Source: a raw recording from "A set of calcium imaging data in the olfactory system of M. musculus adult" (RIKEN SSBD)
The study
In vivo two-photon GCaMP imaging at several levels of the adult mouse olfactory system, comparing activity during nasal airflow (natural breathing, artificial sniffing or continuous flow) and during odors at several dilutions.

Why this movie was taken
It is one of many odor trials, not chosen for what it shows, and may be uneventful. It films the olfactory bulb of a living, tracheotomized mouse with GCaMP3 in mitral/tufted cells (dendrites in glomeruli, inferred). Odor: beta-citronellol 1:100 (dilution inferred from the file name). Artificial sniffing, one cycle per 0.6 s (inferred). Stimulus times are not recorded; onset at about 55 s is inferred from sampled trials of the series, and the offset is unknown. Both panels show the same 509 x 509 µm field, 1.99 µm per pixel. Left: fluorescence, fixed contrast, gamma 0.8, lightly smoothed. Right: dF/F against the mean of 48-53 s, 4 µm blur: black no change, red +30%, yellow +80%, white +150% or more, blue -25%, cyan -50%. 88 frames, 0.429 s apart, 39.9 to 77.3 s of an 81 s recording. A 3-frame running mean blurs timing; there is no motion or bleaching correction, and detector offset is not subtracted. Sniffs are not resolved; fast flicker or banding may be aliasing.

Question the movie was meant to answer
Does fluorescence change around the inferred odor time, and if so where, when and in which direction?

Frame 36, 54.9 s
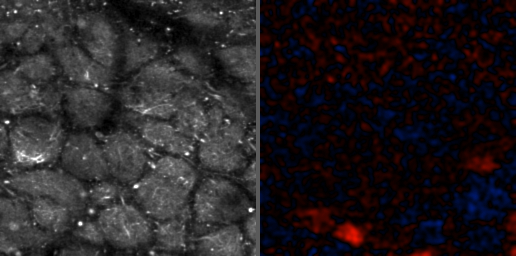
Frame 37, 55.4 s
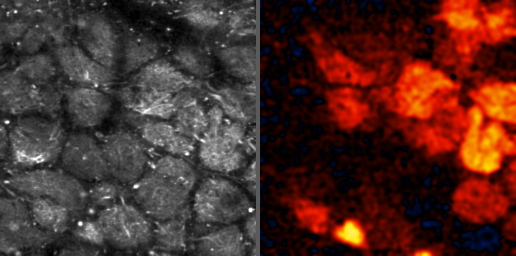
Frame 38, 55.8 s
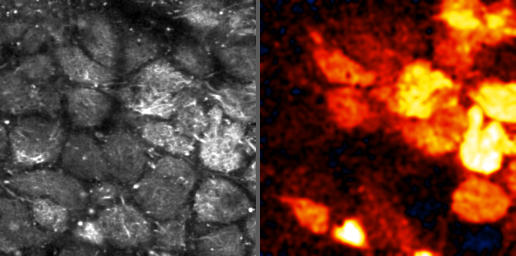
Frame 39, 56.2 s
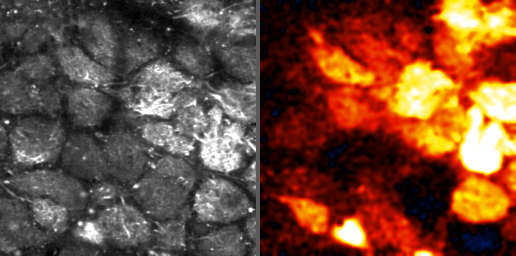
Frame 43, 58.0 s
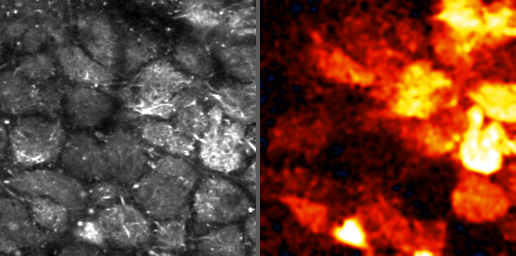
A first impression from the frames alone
Tufts that fade fastest during odor seem to be those that go below baseline afterwards. Seen: the rounded lower-right glomerulus falls from nearly 70% to about 8% while the strongest is still near 75%, and then dips deepest (8-15%) to the end. The area beside the strongest fades during odor and is about 7% low afterwards. The upper-left transient responder also appears patchily dim around 67.8-69.6 s. The early small glomerulus fades least and stays above baseline. Inference: fading during odor and the later dip could be one slow opposing process (interneuron inhibition, terminal depression or a calcium-activated potassium current) that builds during odor and is exposed when excitation stops. The notes treat the two separately. The strongest glomerulus, with a large response but little dip, argues against the dip simply scaling with response size.

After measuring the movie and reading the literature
Post-odor dimming repeats but only loosely follows fading
In one mouse given the same odor three times, 12 of 17 responding clusters of nerve-cell branches dimmed below their resting level after the odor every time, but how deeply they dimmed was only loosely related to how fast they had faded, and about as well related to how restless they were beforehand.

What would decide the cause could not be tested: no blank air, no other odor duration or dose, no drug, one mouse. What follows is about 17 responding glomerular regions in one field over three trials.

Glomeruli are tangles where mitral and tufted dendrites meet sensory axons. Here they brighten at about 55 s, fade during odor and drop near 67 s. The first reader proposed that those fading most go dark afterwards because one slow process does both.

The dips are real. In 12 of 17 responders the level after odor lies below every pre-odor stretch of equal length in all three trials, against 1 of 6 weak or non-responders. Some are only 1-4%, small enough for drift to matter; the lower-right glomerulus is at -16 to -18% (about -11% in the decoded panel).

The rule is weak. Retention and dip correlate at 0.75 in this movie but 0.29 and 0.38, not significant, in the repeats; 0.54 in the mean and 0.40 without two extremes. One of the reader's three examples, the upper-left rounded glomerulus, fades fastest yet ends only 0.6-3.6% low. Five regions with equal fading dip from -1 to -15%. An additive process of dip size covers under a fifth of the lower-right glomerulus's fade (inference).

Pre-odor fluctuation also predicts dip depth: rho -0.73, and -0.71 from a window disjoint from the baseline. But its advantage over fading is not significant (difference 0.16, -0.32 to 0.73), the two tie in 28 um tiles, and each picks three of the five deepest dips. The most restless region dips inconsistently, and fluctuation barely falls during the lower-right dip. Response size predicts nothing.

My reading, about 45% likely, is a temporary reduction of ongoing activity that shows where there was activity to lose, with fading mostly separate. That is inferred. Receptor adaptation cutting odor- and air-driven input together would link the two and is not excluded.

Could processing make this? The running mean blurs timing but cannot make a dip lasting eight seconds or more. Sniff aliasing is a small part of pre-odor power. The unsubtracted offset and display scaling change percentages between glomeruli; both panels give the same signs. The excerpt ends at 77.3 s, so recovery is mostly unseen. Lingering calcium hides a dip in the early small glomerulus and inflates the link.

Nearest known work opened is PMC8059884: glomerulus-specific adaptation, and suppression matching reduced glutamate. What may be new is the relation of dip depth to prior fluctuation, as an exploratory lead only. The source paper could not be read.

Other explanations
A. One slow opposing process builds during odor and is exposed at offset (first reader). For: same sign in 3 of 3 trials, mean rho 0.54, cross-trial 0.19-0.65, left-out trial 0.29-0.63. Against: significant in 1 of 3 trials; upper-left rounded glomerulus; equal fade with different dips; an additive process of dip size (about 17 points) covers under a fifth of the lower-right glomerulus's 94-point fade. A multiplicative form, such as receptor adaptation cutting odor- and air-driven input together, is not excluded and overlaps with the best reading. About 0.3.
B. Residual calcium or lingering odor masks dips in sustained glomeruli and creates part of the link. For: early small still +35-50%; without it rho 0.45 (p 0.08). Against: strongest and top-right return within about 3 s and still dip; in the later window 74.3-77.3 s rho stays 0.54. Contributor; main cause 0.12.
C. Optical: bleaching, drift, focus, haemodynamics. Against: 5 of 6 weak/non-responders do not dip reliably, drift <=0.4 px, patches match glomeruli. May account for the smallest dips (1-3%). Haemodynamics not measured. About 0.08 for the main dips.
D. Shared-baseline arithmetic. Against: cross-trial pairing and a disjoint fluctuation window keep the signs. About 0.05.

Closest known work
Nearest opened: PMC8059884 (passages only): glutamate and calcium at mitral/tufted dendrites; repeatable glomerulus-specific adapting, facilitating and suppressive patterns; suppression below baseline goes with less glutamate. Same: glomerulus-specific adaptation and reduced ongoing drive. Left as possibly new: relating post-odor dip depth to pre-odor fluctuation and fading across glomeruli.
Others opened in passages: PMC13116878: stable glomerulus-specific basal activity, high-basal glomeruli fluctuate; no post-odor dip in passages read. PMC5719977: mitral cells adapt over 40 s, more when initially strong. PMC4585128: habituation for minutes after 30 s odor, attributed to the periphery. PMC8474650: output adapts more than nerve input over repeated pulses. PMC3610170: glomerular GCaMP2 habituation. PMC11908152: excitation and suppression across dose. PMC8127944, PMC4672005 and PMC7335155: nothing relevant in the passages returned (no match in the last).
Not opened: PMC4463813 (abstract): mitral afterhyperpolarization, a candidate mechanism.

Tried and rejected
Clipping as cause of low fading in bright glomeruli: ranking unchanged. Bleaching/focus: most non-responders do not fall. Response size: rho -0.08. Photon noise behind pre-odor SD: split-half covariance leaves it. Overlap of SD window with baseline: disjoint window gives -0.71. Sniff aliasing (expected near 0.67 Hz, attenuated by the running mean): 65-88% of pre-odor power is below 0.4 Hz and 2-14% at 0.55-0.8 Hz in the regions checked. ROI placement: 60 jittered sets, retention-dip 0.45-0.63, SD-dip -0.64 to -0.77. Claim dropped: that fluctuation beats fading (bootstrap spans zero; tie in 28-um tiles). Claim dropped: dips only in responders ('left' dips in 3/3). Silencing during the dip: not supported. Superpixel run failed, replaced by tiles. The fluctuation test was devised after seeing the main movie, so exploratory. Searches used up.

